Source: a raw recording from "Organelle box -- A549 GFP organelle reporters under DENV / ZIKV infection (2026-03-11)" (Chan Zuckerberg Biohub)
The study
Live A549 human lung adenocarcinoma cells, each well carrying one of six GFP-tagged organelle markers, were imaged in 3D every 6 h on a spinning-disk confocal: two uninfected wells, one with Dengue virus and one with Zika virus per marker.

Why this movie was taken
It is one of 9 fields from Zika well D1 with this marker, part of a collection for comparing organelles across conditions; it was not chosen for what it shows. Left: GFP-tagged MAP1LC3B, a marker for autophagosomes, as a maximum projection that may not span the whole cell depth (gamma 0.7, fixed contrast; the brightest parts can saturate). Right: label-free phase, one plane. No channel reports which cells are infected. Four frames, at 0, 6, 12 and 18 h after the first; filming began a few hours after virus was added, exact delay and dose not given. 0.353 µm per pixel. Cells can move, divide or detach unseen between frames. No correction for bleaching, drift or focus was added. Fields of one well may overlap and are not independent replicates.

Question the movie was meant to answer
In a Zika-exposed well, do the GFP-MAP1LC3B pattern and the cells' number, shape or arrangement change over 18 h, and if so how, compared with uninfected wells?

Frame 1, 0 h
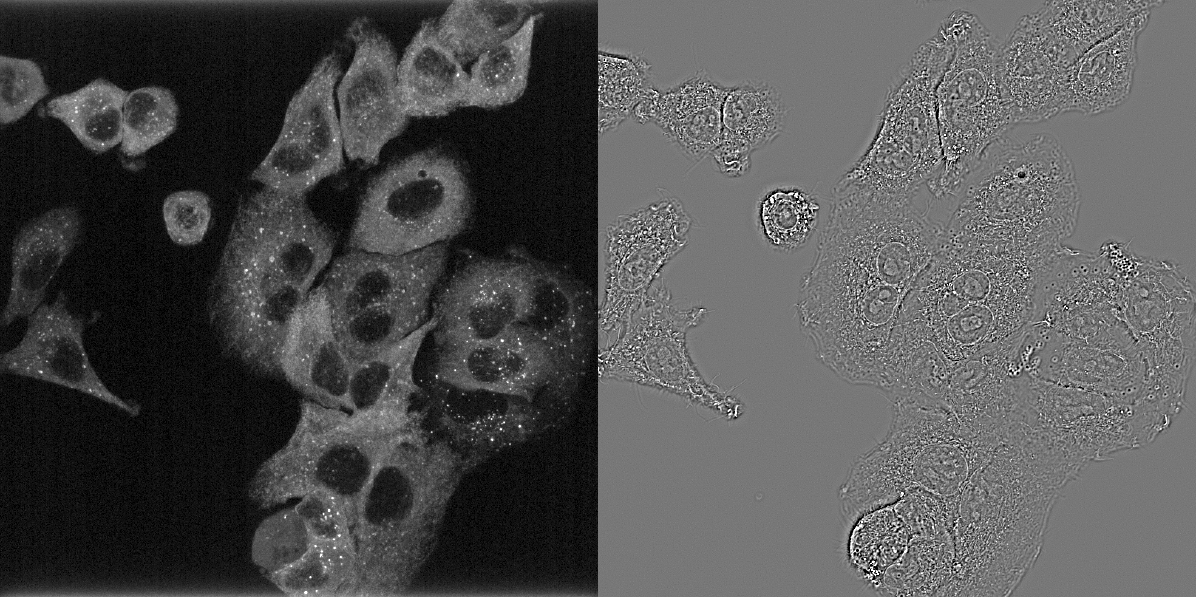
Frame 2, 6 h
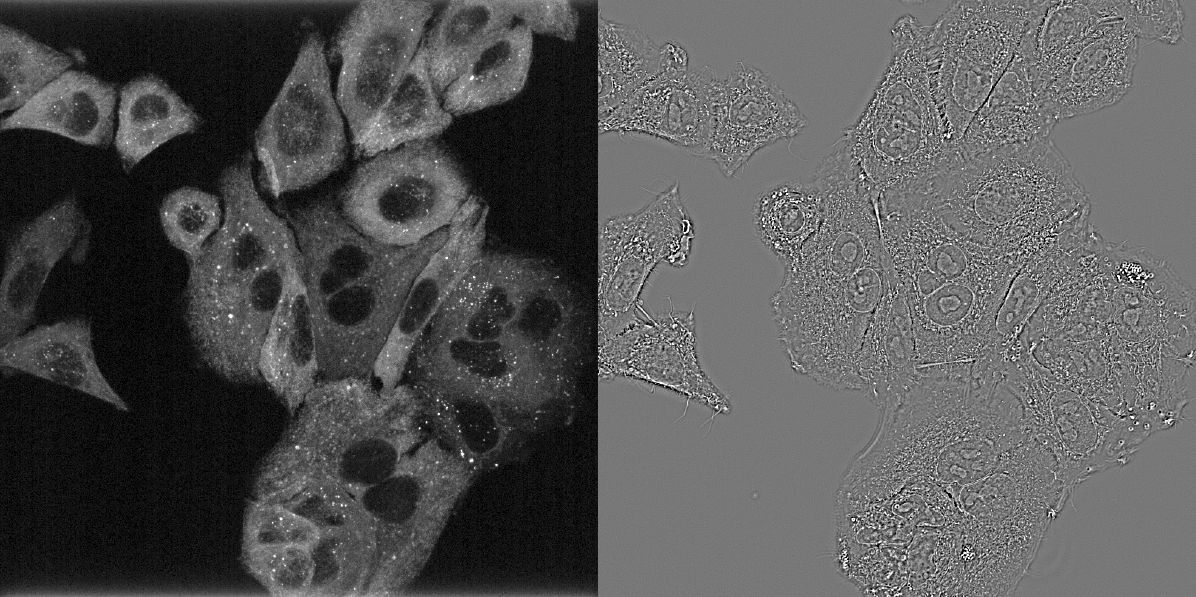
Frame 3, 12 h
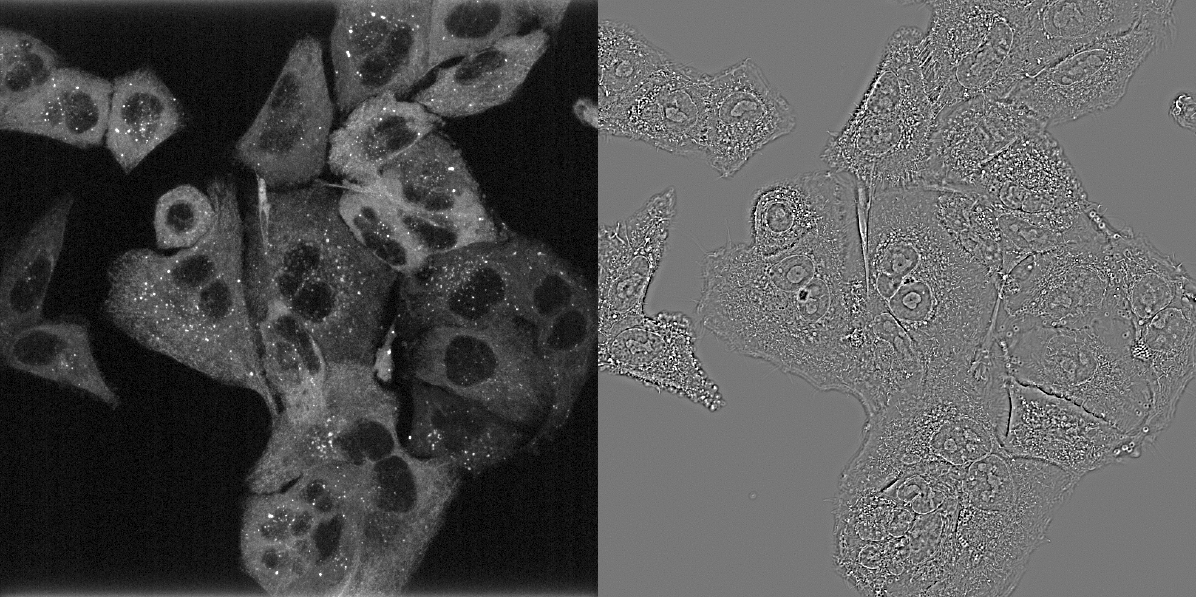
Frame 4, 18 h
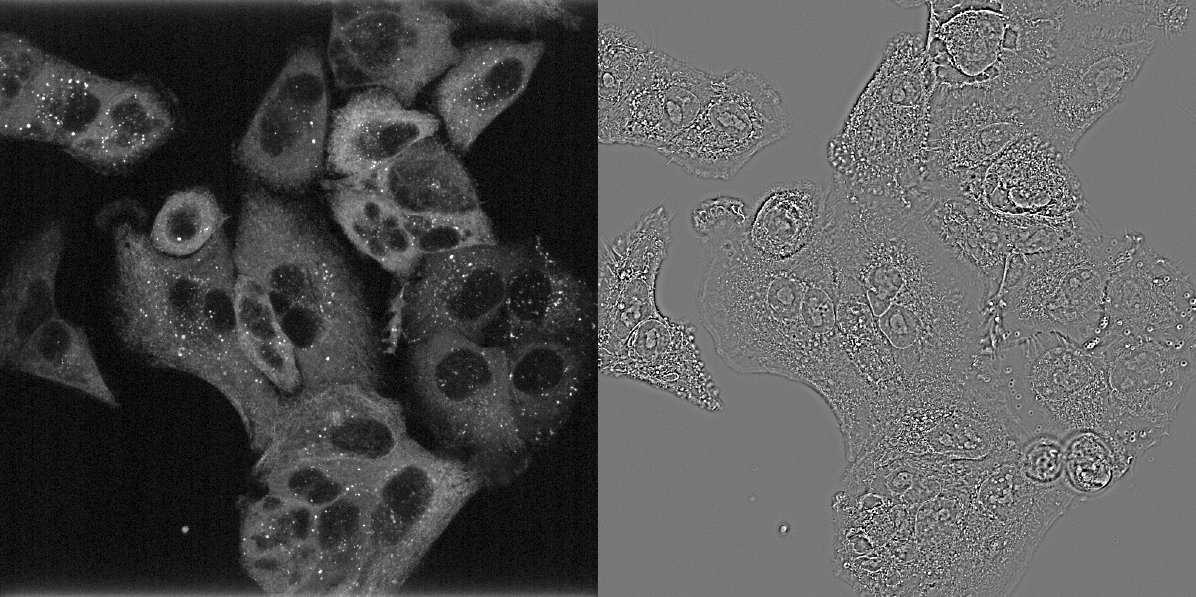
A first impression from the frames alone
Two neighbouring spindle cells may both go from one nucleus to several nuclear compartments. Seen: at 0 h the two bright cells lie side by side, each with one smooth LC3-free nucleus, and at 6 h they are spindles, each still with one nucleus. By 12-18 h the body in the left spindle's place is a compact lens with at least two compartments. The strand from the right spindle's remnant leads to a crowd cell with several compartments. Inference: the pair may be sisters that divided nearly together with incomplete or failed cytokinesis, or squeezing between spread neighbours may have lobed both nuclei. The notes treat the crowd cell and the spindles separately, so a shared history is a new reading. Identity across 6 h gaps is uncertain, and overlapping cells could mimic it.

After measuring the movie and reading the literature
Multi-part nuclei near two spindle cells
Two neighbouring cells each have one nucleus for six hours and bodies with several nucleus-like compartments later lie near their places, but only one of the two can be followed plausibly, the other more likely keeps one nucleus, and similar multi-part nuclei occur in an uninfected well.

The tests that would settle this, short-interval tracking with nuclear and membrane labels or the original stack, cannot be run on four maximum projections. Projection overlap alone could produce some of the compartments.

At 0 h two LC3-bright cells lie side by side, each with one smooth nucleus; at 6 h they are spindles, still with one nucleus each (159 to 207 µm2 left, 157 to 177 µm2 right). That is seen.

One of two has a plausible later track. At 12 h a bright lens in the left cell's place holds a dark bent compartment and a paler one, and at 18 h three or four compartments in one outline. Summed GFP is level to 12 h, then falls from 1075 to 685, and 18 h phase shows no clear envelopes, both against a secure reading as one multinucleate cell.

On the right the strand from the spindle's remnant reaches the junction of two crowd bodies and in phase runs to the right-hand one. That body lies where the spindle's upper end was and has one main nucleus of 172 µm2 with a branched nucleolus. The multi-compartment body is its neighbour. GFP is equal at 12 h, and budgets do not close, so I put only about 60% on the spindle having stayed mononucleate. Three bodies become four, so an unseen division or arrival is likely.

Bodies with three or more compartments also occur without virus: by unblinded eye at 18 h, about 3 and 0 in two uninfected fields, 3, 4 and 2 in Zika, 1 in Dengue. Raw hole counts overlap, but per large hole they are higher in Zika (1.1-2.2) and Dengue (1.2) than uninfected (0.69, 0.83). The detector marks shadows too, so I claim neither an excess nor its absence.

Does division leave such nuclei? Of six rounded or dividing figures followed, one clearly (uninfected2_3: 3 and 2 compartments at 18 h) and one plausibly did, two were followed by single-nucleus bodies, and two could not be followed. In uninfected1_2 a pair with about four compartments at 0 h lies where two bilobed nuclei are at 18 h. So division is possible, not established.

Squeezing is disfavoured, as nuclei were smooth when most squeezed. Paired failed cytokinesis has no direct support; in RPE-1 it left nuclei regular, unlike mitotic slippage. Zika-linked mitotic errors are known in neural progenitors but are untested here. The nearest opened paper scores lobulated nuclei in A549; untreated A549 elsewhere were not notably polynucleated, so I speak only of the fields opened.

The record has no paper and does not mention this. What remains is a familiar nuclear shape, one plausible track and one doubtful one.

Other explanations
1. Projection overlap: the GFP is a maximum projection, so a second cell over or under the lens or crowd body could add compartments. For: spread neighbours overlap, pale disc beside a dark bent compartment at 12 h, piled crowd. Against: one smooth outline at 18 h. About 30% for the left; not exclusive of the main account.
2. One parent (right spindle or large round cell) divided between 6 and 12 h into the two crowd bodies. For: three bodies become four, equal GFP at 12 h. Against: about 453 µm2 of nuclear area against 177 in the spindle; GFP budget does not close. About 30%.
3. Sisters with nearly simultaneous failed cytokinesis (first reader). For: side by side at 0 h. Against: no sisterhood or rounding seen, right track favours one nucleus. About 4%.
4. Squeezing lobed both nuclei. For: elongated at 6 h. Against: smooth and single when most squeezed; compartments occur in control cells that are not spindles. About 10%.
5. LC3-free vacuoles or a dying cell. For: 18 h phase shows granules without envelopes; lens GFP falls. Against: 12 h lens compartments look nucleolated. About 20% for the smallest compartments.
6. Virus-driven mitotic error. For: reported in neural progenitors; ratio above and unblinded counts are higher in Zika fields. Against: present in an uninfected field, one Zika well, infection unmarked, poor detector. About 10%.

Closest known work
Nearest opened: PMC11647624 (passages): crumpled or lobulated nuclei scored in A549, increased by TGF-beta through vimentin; same cell line and kind of shape, but fixed, no virus, no tracking, and lobulated is not the same as separate compartments. PMC13672370 (passages): mitotic slippage, not cytokinesis failure, gives deformed nuclei in RPE-1 by H2B imaging; induced, other cells. PMC6199859 (passages): polynucleated A549 after staurosporine, a significant fraction in treated but not untreated cultures, which goes against multinucleation as normal for A549 in general; I claim it only for the fields opened here. PMC5180086 (passages): Zika raises abnormal mitoses and micronuclei in neural progenitors, with mock control. PMC5303270 (keyword search of text, no match). PMC13288479 (passages): Zika/West Nile aggresomes in A549; nothing on multi-part nuclei in passages returned. PMC11338266, PMC12867410 (openings only): nuclear deformation in confined migration. Left as new: only the unproved paired sequence from spindles to multi-part nuclei.

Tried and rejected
Cytoplasmic GFP to assign the right spindle (equal at 12 h). Integrated GFP to close the crowd lineage (unequal; hand outlines and a maximum projection do not conserve signal). Otsu segmentation to count compartments (merged them). Hole counts as a Zika-versus-control rate (false positives; direction depends on normalisation). Division as the general cause (1 clear and 1 plausible of 6 figures). My first wording that multi-part nuclei are common in both uninfected fields: narrowed, since bodies with 3 or more compartments were seen in 1 of 2 at 18 h.

